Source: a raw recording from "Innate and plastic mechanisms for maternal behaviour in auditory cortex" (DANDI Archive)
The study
Isolated mouse pups emit ultrasonic distress calls. The authors imaged calcium in excitatory or inhibitory neurons of the auditory cortex of female mice during tones, pup calls and tempo-morphed calls, to ask how much call sensitivity is innate and how pup experience and oxytocin affect it.

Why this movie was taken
To record excitatory neurons in a C57BL/6 virgin female co-housed with a mother and litter while slowed calls were played, tested for retrieval every 12 h and imaged 24 h after her first retrieval. Calls with changed inter-syllable intervals were played during imaging; sound times are not stored. In vivo two-photon imaging; a cell brightens as calcium rises with firing. The indicator is not named. One grey panel, about 3.9 frames per second, 0 to 58.62 s, an excerpt (raw frames 386-619 of 1220). A 5-frame (1.3 s) running mean and slight spatial smoothing blur brief events; fixed contrast; no motion or bleaching correction. Fine flickering grain is photon noise. Scale not recorded; orientation may be rotated or mirrored.

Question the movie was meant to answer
Do excitatory neurons in this field change brightness during playback of tempo-morphed calls, and if so which cells and when?

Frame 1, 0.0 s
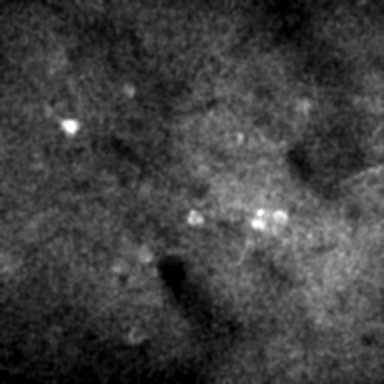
Excitatory neurons of the auditory cortex sit here in a dense felt of their own dendrites and axons, and the calcium indicator reports their firing: spikes open voltage-gated calcium channels, calcium rises in the soma within milliseconds, and pumps clear it over roughly a second. Thalamic and local cortical inputs drive these cells, while inhibitory neurons, not targeted here, limit when they fire. In other work, maternal experience shifts this balance so that pup calls evoke stronger responses. This female retrieved pups for the first time a day ago, so the experiment asks whether her excitatory cells respond to calls at altered tempo.

At this moment only a few somata stand out: one very bright isolated cell, a tight cluster with a thin neurite nearby, and another single soma. Some look ring-like, as expected when indicator stays out of the nucleus. Most other neurons are probably near resting calcium and merge into the diffuse neuropil glow, whose patchiness may partly reflect uneven expression. The dark elongated gaps are probably blood vessels, which lack indicator and shadow tissue beneath. One frame cannot separate firing from heavy expression or poor health in the brightest cells; only changes over time can.

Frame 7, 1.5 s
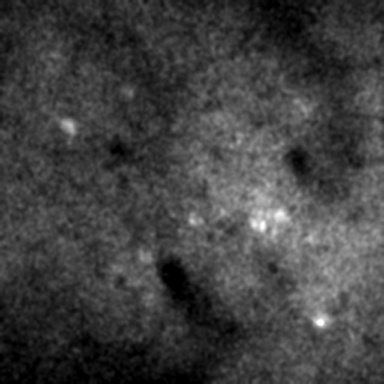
Several neurons are probably clearing calcium together after firing that began before this excerpt. The isolated bright cell loses most of its excess brightness by 2 s, with a decay constant near 0.8 s, which suits an indicator releasing calcium once spiking stops. Over the same second the single soma beside the cluster, a faint ring-shaped soma by the tail of the large vessel and an angular soma near the smaller vessel gap also dim. The thin neurite below the cluster and the long process at the tissue edge fade too, as recently active dendrites or axons would. A drift in depth could dim them all, but the unlabelled vessels keep their darkness to within photon noise, so falling calcium fits better; a slight change of depth at the very start cannot be excluded. A shared fall like this could follow a call, but sound times are unknown.

A compact soma across the large vessel does the opposite: it is absent at 1.0 s, appears at 1.3 s and brightens by 1.5 s. It is probably a neuron starting to fire.

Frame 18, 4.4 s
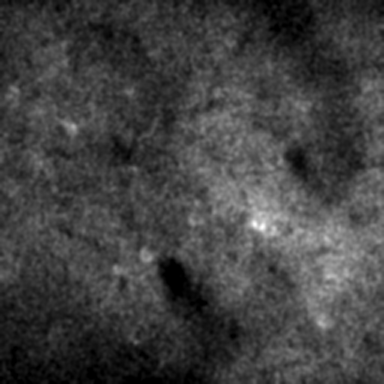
A compact soma across the large vessel fires strongly here, and it is not alone. It goes from barely visible at 1.0 s to its peak at 2.0-2.6 s, then decays with a time constant of about 1.2 s to a faint remnant by 4.4 s. This fast rise and slower fall is what a burst of spikes followed by calcium clearance would give, and the running mean probably makes the true onset look slower. The vessels hold steady within photon noise, so a soma merely crossing the focal plane is unlikely.

The single soma beside the cluster rebounds from 1.5 to 3.1 s, several smaller somata in the bright neuropil peak at about 2.3 s, and that neuropil itself brightens by about 7%. Neuropil signal pools many axons and dendrites, so local inputs were probably active with the cells. The isolated bright cell keeps dimming meanwhile, which argues against a change in laser power. The cluster's right-hand member decays from about 2 s, probably clearing calcium. This is a candidate population response, perhaps to a call, but without sound times it could be spontaneous.

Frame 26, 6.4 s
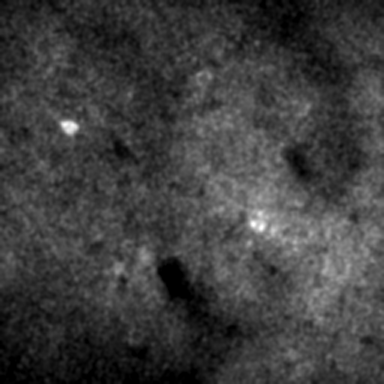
Activity now includes the isolated bright cell, while the compact soma across the large vessel finishes clearing its calcium. From about 5.1 s the isolated soma climbs to a bright, filled body by 6.1-6.4 s, as spikes loading it with calcium would produce; the running mean stretches even a sudden onset to about a second, so the burst may have started abruptly. The vessels and background texture stay as they were, so a depth shift is not needed to explain the rise. Its lack of a visible dark nucleus could reflect strong expression, poor health or the level of the slice.

Other cells change at staggered times rather than in one step. Neuropil around the isolated cell is about 5% brighter near 5 s, a faint soma beside the large vessel brightens briefly at 5.4-5.9 s, and a ring-shaped soma higher up emerges at about 6 s, its dark centre marking a nucleus free of indicator. These are probably small calcium transients, so the population looks active but not synchronised. The cluster's paired bodies stay bright without a clear burst.

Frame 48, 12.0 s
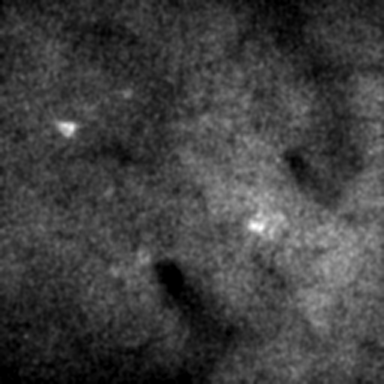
The isolated bright cell clears calcium and then begins to fire again. It dims from 6.4 s with a time constant of about 2 s, reaching a low plateau by about 9.2-10.2 s, while the vessels and tissue texture do not change. The ring-shaped soma higher up fades over the same few seconds, which is also consistent with a small transient ending. The decay is slower than the compact soma's earlier one, so the isolated cell may have tapered its firing or may hold more indicator, which buffers calcium.

Recovery starts at about 10.8 s. The brain then slips sideways by a small fraction of a soma width at about 11.5-12.5 s, the one clear movement so far, and the outlines of vessels and of this soma change briefly with it. Because the cell was already brightening before the slip, renewed firing is the likelier cause, although the movement may alter the shape seen at 12.0 s.

The cluster's paired bodies stay bright throughout. No coordinated population response appears, and call times are unknown.

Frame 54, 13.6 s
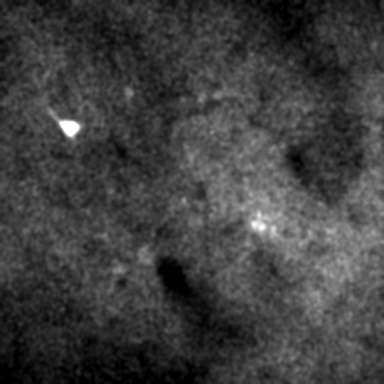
The isolated bright cell fires strongly. It was already bright at 12.0-12.3 s, its body is saturated by 13.1 s, and a thin process, probably a dendrite, lights up from its upper corner by 13.1-13.6 s. Spikes load the soma with calcium and can back-propagate into dendrites, which would explain both. The sideways slip of the brain ends by about 12.8 s and the vessels return to place, yet the soma and dendrite go on brightening, so movement is not the main cause. Saturation hides any further rise.

A small soma beyond the dark streak also brightens at about 12.8-13.8 s. It is the one other cell seen rising at nearly the same time, but it could have been affected by the slip that had just ended, so this is weak evidence for a shared response. The cluster's bodies do not clearly brighten.

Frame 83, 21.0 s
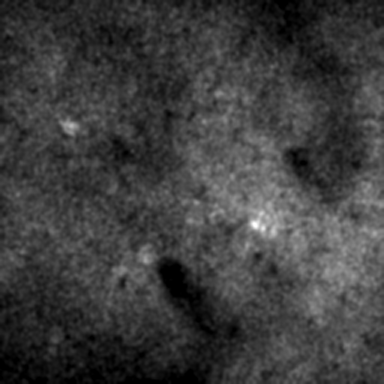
The isolated bright cell sustains its firing and then clears calcium. Its soma stays saturated to about 17.7 s, is clearly dimmer at 18.4 s and is near its resting level by 21.0 s, falling with a time constant of about 2.6 s. The vessels and texture stay constant, so the fall is a real loss of calcium signal. It is slower than the compact soma's decay near 3 s, which suggests that spiking tapered off or that abundant indicator buffers the calcium; in other work the same indicator decayed more slowly when expressed from virus than in transgenic cortex [PMC4177405]. Saturation hides when the decline began. The dendrite fades by about 16 s, well before the soma, as a thin process with a large surface for its volume might clear calcium quickly.

Such deep dimming makes constant heavy expression or poor health less likely as the whole explanation. One faint soma beside the large vessel brightens briefly at 16.1-16.6 s, and the neuropil is about 3% brighter near 19 s, both out of step with the isolated cell. The cluster stays bright, and no clear shared response appears.

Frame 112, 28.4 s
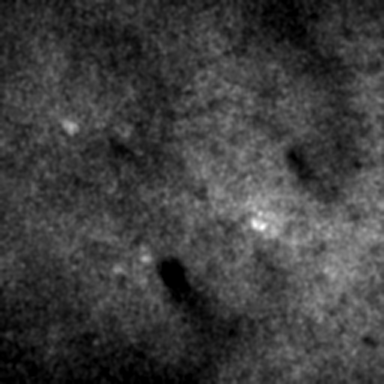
The isolated bright cell fires again after a quiet spell. Its soma continues to dim until about 24.1 s, as calcium clearance would predict, rises from 25.3 s to a peak at about 26.6 s and is back near its resting level by 28.4 s. Vessel signal and tissue texture stay within photon noise throughout, so the cell's calcium changed rather than the slice. The fall is faster than after the long bout that ended near 18 s, with a time constant under a second, as a short burst would give.

One of the two small somata beside the large vessel brightens at 26.4-26.6 s, nearly together with the isolated cell, and the neuropil is about 3% brighter around 25.6 s. This overlap could be common drive, but two cells once are not enough to show it. The cluster's paired bodies stay bright; the rearranging outlines seen there are mostly photon noise. Spontaneous and call-driven firing cannot be separated without sound times.

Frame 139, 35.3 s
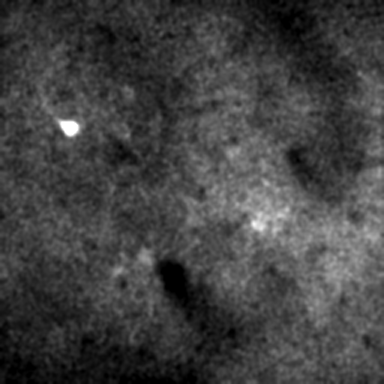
The isolated bright cell begins another, stronger bout of firing. Its soma is dim from 28.4 to 31.7 s, rises from about 32.3 s and is saturated from 33.0 s through 35.3 s, with its dendrite bright again by 33.0-34.6 s. The triangular body and a faint stub of the same process were already visible while the cell was dim, so the plane had not moved onto them; spikes loading soma and dendrite with calcium explain the brightening. Staying saturated for more than two seconds suggests repeated spikes, although clipping hides any decay. The dendrite already weakens by 35.3 s while the soma stays clipped, much as in the bout that began near 13 s.

Other activity follows the isolated cell's onset by about two seconds. From about 34.8 s a small soma in the central neuropil brightens, the cluster's right-hand member rises modestly, and neuropil in several parts of the field gains about 3-6%. This could be a weak shared response, though the isolated cell clearly started first, and sound times are unknown.

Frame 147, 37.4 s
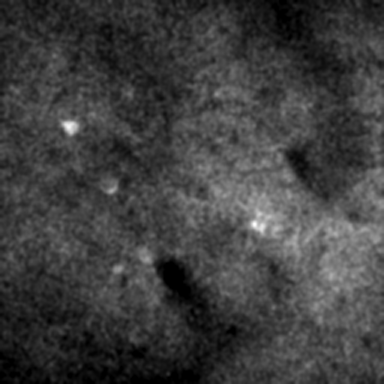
A second excitatory neuron starts to fire as the isolated bright cell clears calcium. Between the isolated cell and the large vessel, a soma that was invisible at 36.6 s appears by 37.1 s as a thin crescent of cytoplasm around a dark nucleus and is brighter at 37.4 s. That shape suggests indicator excluded from the nucleus, as in a healthy neuron, and the sudden onset with steady vessels around it is best explained by spikes raising its calcium.

The isolated cell remains partly saturated to about 36.9 s, then drops below clipping by 37.1-37.4 s, after its dendrite has faded. Slower spiking with continued pumping would do this.

Just before, at about 35.6-36.6 s, several faint somata peak close together: the cluster's right-hand member, a small soma in the central neuropil, one beyond the dark streak, and a ring-shaped soma by the tail of the large vessel. Neuropil is about 5% brighter at 35.6 s. These small rises could be a weak population response, but each is near the limit of the noise.

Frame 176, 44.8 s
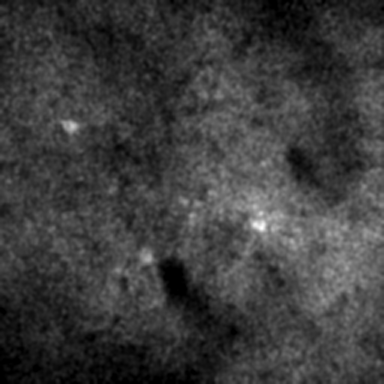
The isolated bright cell renews its firing, then clears calcium as spiking stops. After a brief trough at about 37.9 s its soma brightens again, is saturated with the dendrite visible by 39.2-40.7 s and stays partly saturated to 43.8 s before dropping to a dim triangle by 44.8 s. The dendrite has faded by about 41.5 s, again well before the soma. The final fall has a time constant near 1 s with the vessels steady, as clearance after spikes cease would produce. My 37.4 s reading of a waning bout was therefore a pause.

The crescent-shaped soma peaks at about 37.9 s and fades by about 40 s, a single calcium transient with a decay under a second. A faint soma next to the isolated cell then brightens at 39.2-41.0 s and again at 42.5-43.5 s. During that second rise the cluster's right-hand member, an angular soma near the smaller vessel gap and a small soma beside the cluster also peak, at 43.0-43.5 s. This is a small group active together, weak individually, and without sound times it cannot be tied to a call.

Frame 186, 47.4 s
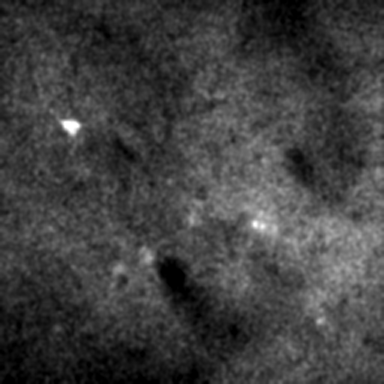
The isolated bright cell starts another bout of firing from a quiet baseline. Its soma stays dim to about 46.1 s, brightens by 46.6 s and is saturated by 46.8-47.4 s, with a faint dendrite back at its upper corner. The vessels and tissue texture do not change over the same second, so spikes loading soma and dendrite with calcium are the likely cause; the running mean probably slows an abrupt onset.

A compact soma across the large vessel becomes visible again by 47.4 s, in the same place as the strong transient near 2 s but far dimmer. It is probably firing weakly, since it has been near background for most of the intervening time while the tissue stayed in place. The cluster's paired bodies do not clearly brighten, and most of the other somata active earlier are quiet, so a broad response has not appeared yet.

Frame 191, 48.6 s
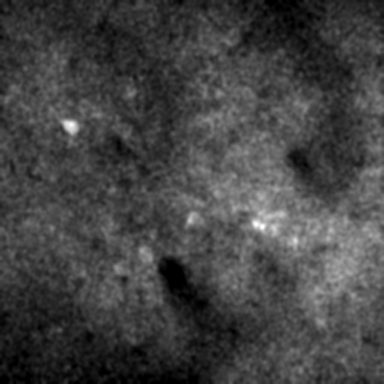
A broader set of inputs becomes active as the isolated bright cell clears calcium from a short bout. Its soma is partly saturated at 47.6 s, drops below clipping by about 48.4 s and is smaller by 48.6 s as its dendrite weakens, which pumps would produce once spiking slows. The vessels and texture remain steady, so a different slice through the cell is unlikely.

The single soma between the cluster and the large vessel rises from about 47.4 s and peaks at 48.1 s, as a calcium transient would. A short streak, probably neurite, appears beside the cluster from about 48.1 s. Neuropil brightens across the field at the same time, by about 5-10% in most regions by 48.6 s. Because neuropil pools many axons and dendrites, this probably reflects widespread input or local firing. The vessel lumen does not rise with it, which argues against a brighter laser. The compact soma across the large vessel is weakly lit and fading. The timing could fit a response to a call, but sound times are not stored.

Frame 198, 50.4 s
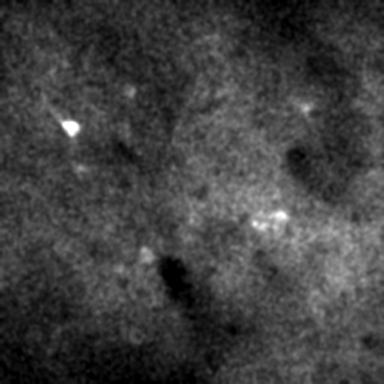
Several neurons brighten together here, one of the clearest candidates for a population response so far. From about 48.9 s the cluster's right-hand member swells into a bright body at the end of its short streak, an angular soma appears near the smaller vessel gap, and small somata beyond the dark streak and next to the isolated cell rise with them, all peaking near 49.7-50.7 s. A ring-shaped soma by the tail of the large vessel brightens more weakly. The neuropil was brightest just before, at about 48.6-49 s, as if widespread input preceded or accompanied the firing. Such overlap among these cells is unlikely by chance.

The isolated bright cell joins in: it dips to 49.1 s, brightens by 49.7 s as the dendrite strengthens, and is saturated by about 49.9-50.4 s. The single soma that peaked at 48.1 s is fading, so the cells take part at different times.

The vessels and tissue texture stay close to their average, so refocusing is a poor explanation, although a very small depth change cannot be excluded. Common drive by a call would produce this, and so would a spontaneous network event; sound times are missing.

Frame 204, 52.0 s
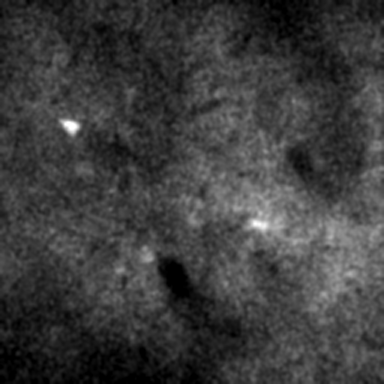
The neurons that fired together near 50 s now clear their calcium, which supports a shared burst. The cluster's right-hand member and the angular soma near the smaller vessel gap fall together from about 50.7 s, with time constants of 0.7-0.9 s, and are nearly gone by 51.7-52.0 s. These rates suit calcium leaving soma and indicator after spikes stop. The small soma beyond the dark streak and the faint ring by the tail of the large vessel fade as well, and the neuropil drops to a low by about 51.8 s. Unlabelled vessels stay unchanged within photon noise, so a slice sliding out of focus is less likely than falling calcium.

The isolated bright cell and its faint neighbour decline more slowly. The isolated cell loses its dendrite by about 51.5 s, yet its soma is still very bright at 52.0 s, and the neighbour remains raised. Continued spikes or stronger calcium buffering could hold them up. The members of the group therefore share their onset better than their decay.

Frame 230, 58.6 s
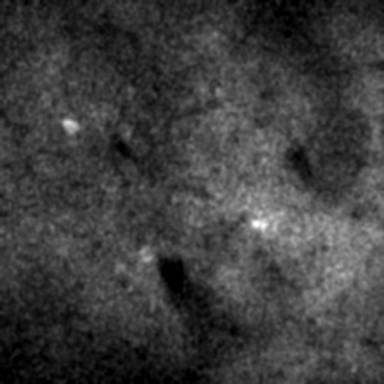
The isolated bright cell goes through one last bout of firing and then clears calcium. Its soma eases to a low at about 53.2 s, brightens gradually from 54.3 s, is saturated by 56.1-56.3 s with its dendrite faintly back, and falls from 57.3 s to about its 54 s level by 58.6 s. The best evidence is this smooth rise and fall over about four seconds while the vessels keep their positions. The tissue texture differs slightly from its average in the last two seconds, so a small contribution from depth to the final dimming cannot be excluded.

Few others join. A small soma beyond the dark streak rises modestly at 56-58 s, neuropil on the isolated cell's side of the large vessel brightens by about 9% near 55.8 s, and the faint soma next to the isolated cell fades after 54.5 s. The cluster's pair persists without a clear burst.

Over this excerpt one excitatory cell fires repeatedly, and several others fire briefly, most together in the first seconds and near 50 s. Without sound times, neither pattern can be assigned to calls.

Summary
Excitatory neurons of auditory cortex integrate thalamic and local input. Their spikes admit calcium, which brightens the indicator until pumps clear it, while untargeted inhibitory cells limit firing. In this excerpt one isolated neuron fired in repeated bouts. It was bright at about 6 s, saturated at 13-17.7 s, near rest by 21-25 s, bright again near 26.6 s, and saturated around 33-37 s and 39-43.8 s. After a quiet spell at 45-46 s it brightened again near 47, 50 and 56 s, and was dimming at 58.6 s. A thin process, probably a dendrite, lit up in its strongest bouts and faded before the soma.

Other neurons fired more briefly. A compact soma across the large vessel gave a strong transient at 1.3-4.4 s, a crescent-shaped soma gave one at 37-39 s, and a group of faint somata rose together in the first seconds and near 50 s, with brighter neuropil. Apart from a small sideways slip at 11.5-12.5 s, the tissue held its place: the unlabelled vessels varied no more than photon noise predicts. Most appearances and disappearances are therefore probably calcium changes, though a very slight depth drift, mainly at the start and end, cannot be excluded.

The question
Partly. Yes, cells change brightness during the playback recording. The isolated neuron does so repeatedly, at the times above. The compact soma peaks at 2.0-2.6 s and returns weakly at 47.4-48.4 s, and the crescent-shaped soma peaks at 37.9 s. The single soma beside the cluster peaks at about 0, 2 and 48.1 s. The cluster's right-hand member, an angular soma near the smaller vessel gap and a small soma beyond the dark streak are bright at the start and again at 49.7-50.4 s, with weaker rises near 36 and 43 s. The overlap in the first seconds and near 50 s is greater than chance, so these are candidate population responses. Sound times are missing, so the movie cannot say whether calls drove them or show any effect of tempo. In other work, call responses in co-housed virgins grew up to the first retrieval and were smaller 24 h afterwards [PMC8387235], so weak responses would not be surprising at this stage.

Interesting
First, the isolated neuron fires for several seconds at a time, largely out of step with the neuropil, whereas the fainter cells act briefly and together. It may be selectively driven or intrinsically burst-prone, or may buffer calcium with excess indicator. I am confident it is active and unsure why. Repeated sound-aligned trials with silent periods would test whether the group events follow calls.

Second, this neuron's soma lacks a visible dark nucleus even when it is dim and unsaturated, unlike the crescent-shaped soma. Indicator may have entered its nucleus through strong expression, which is treated elsewhere as a sign of poor health [PMC4177405], although slice level could hide the nucleus. Its slow decay after the bout ending near 18 s would fit heavy buffering. My confidence is low to moderate. Z-stacks with a nuclear marker, and imaging over days, would decide.

Third, the cluster's paired bodies persist without clear transients while their right-hand neighbour flashes on and off. The pair could be quiet, overfilled neurons, bright dendritic pieces or autofluorescent material. I am fairly sure they persist but not what they are. Spectral imaging, z-stacks and strong tones would help distinguish these.

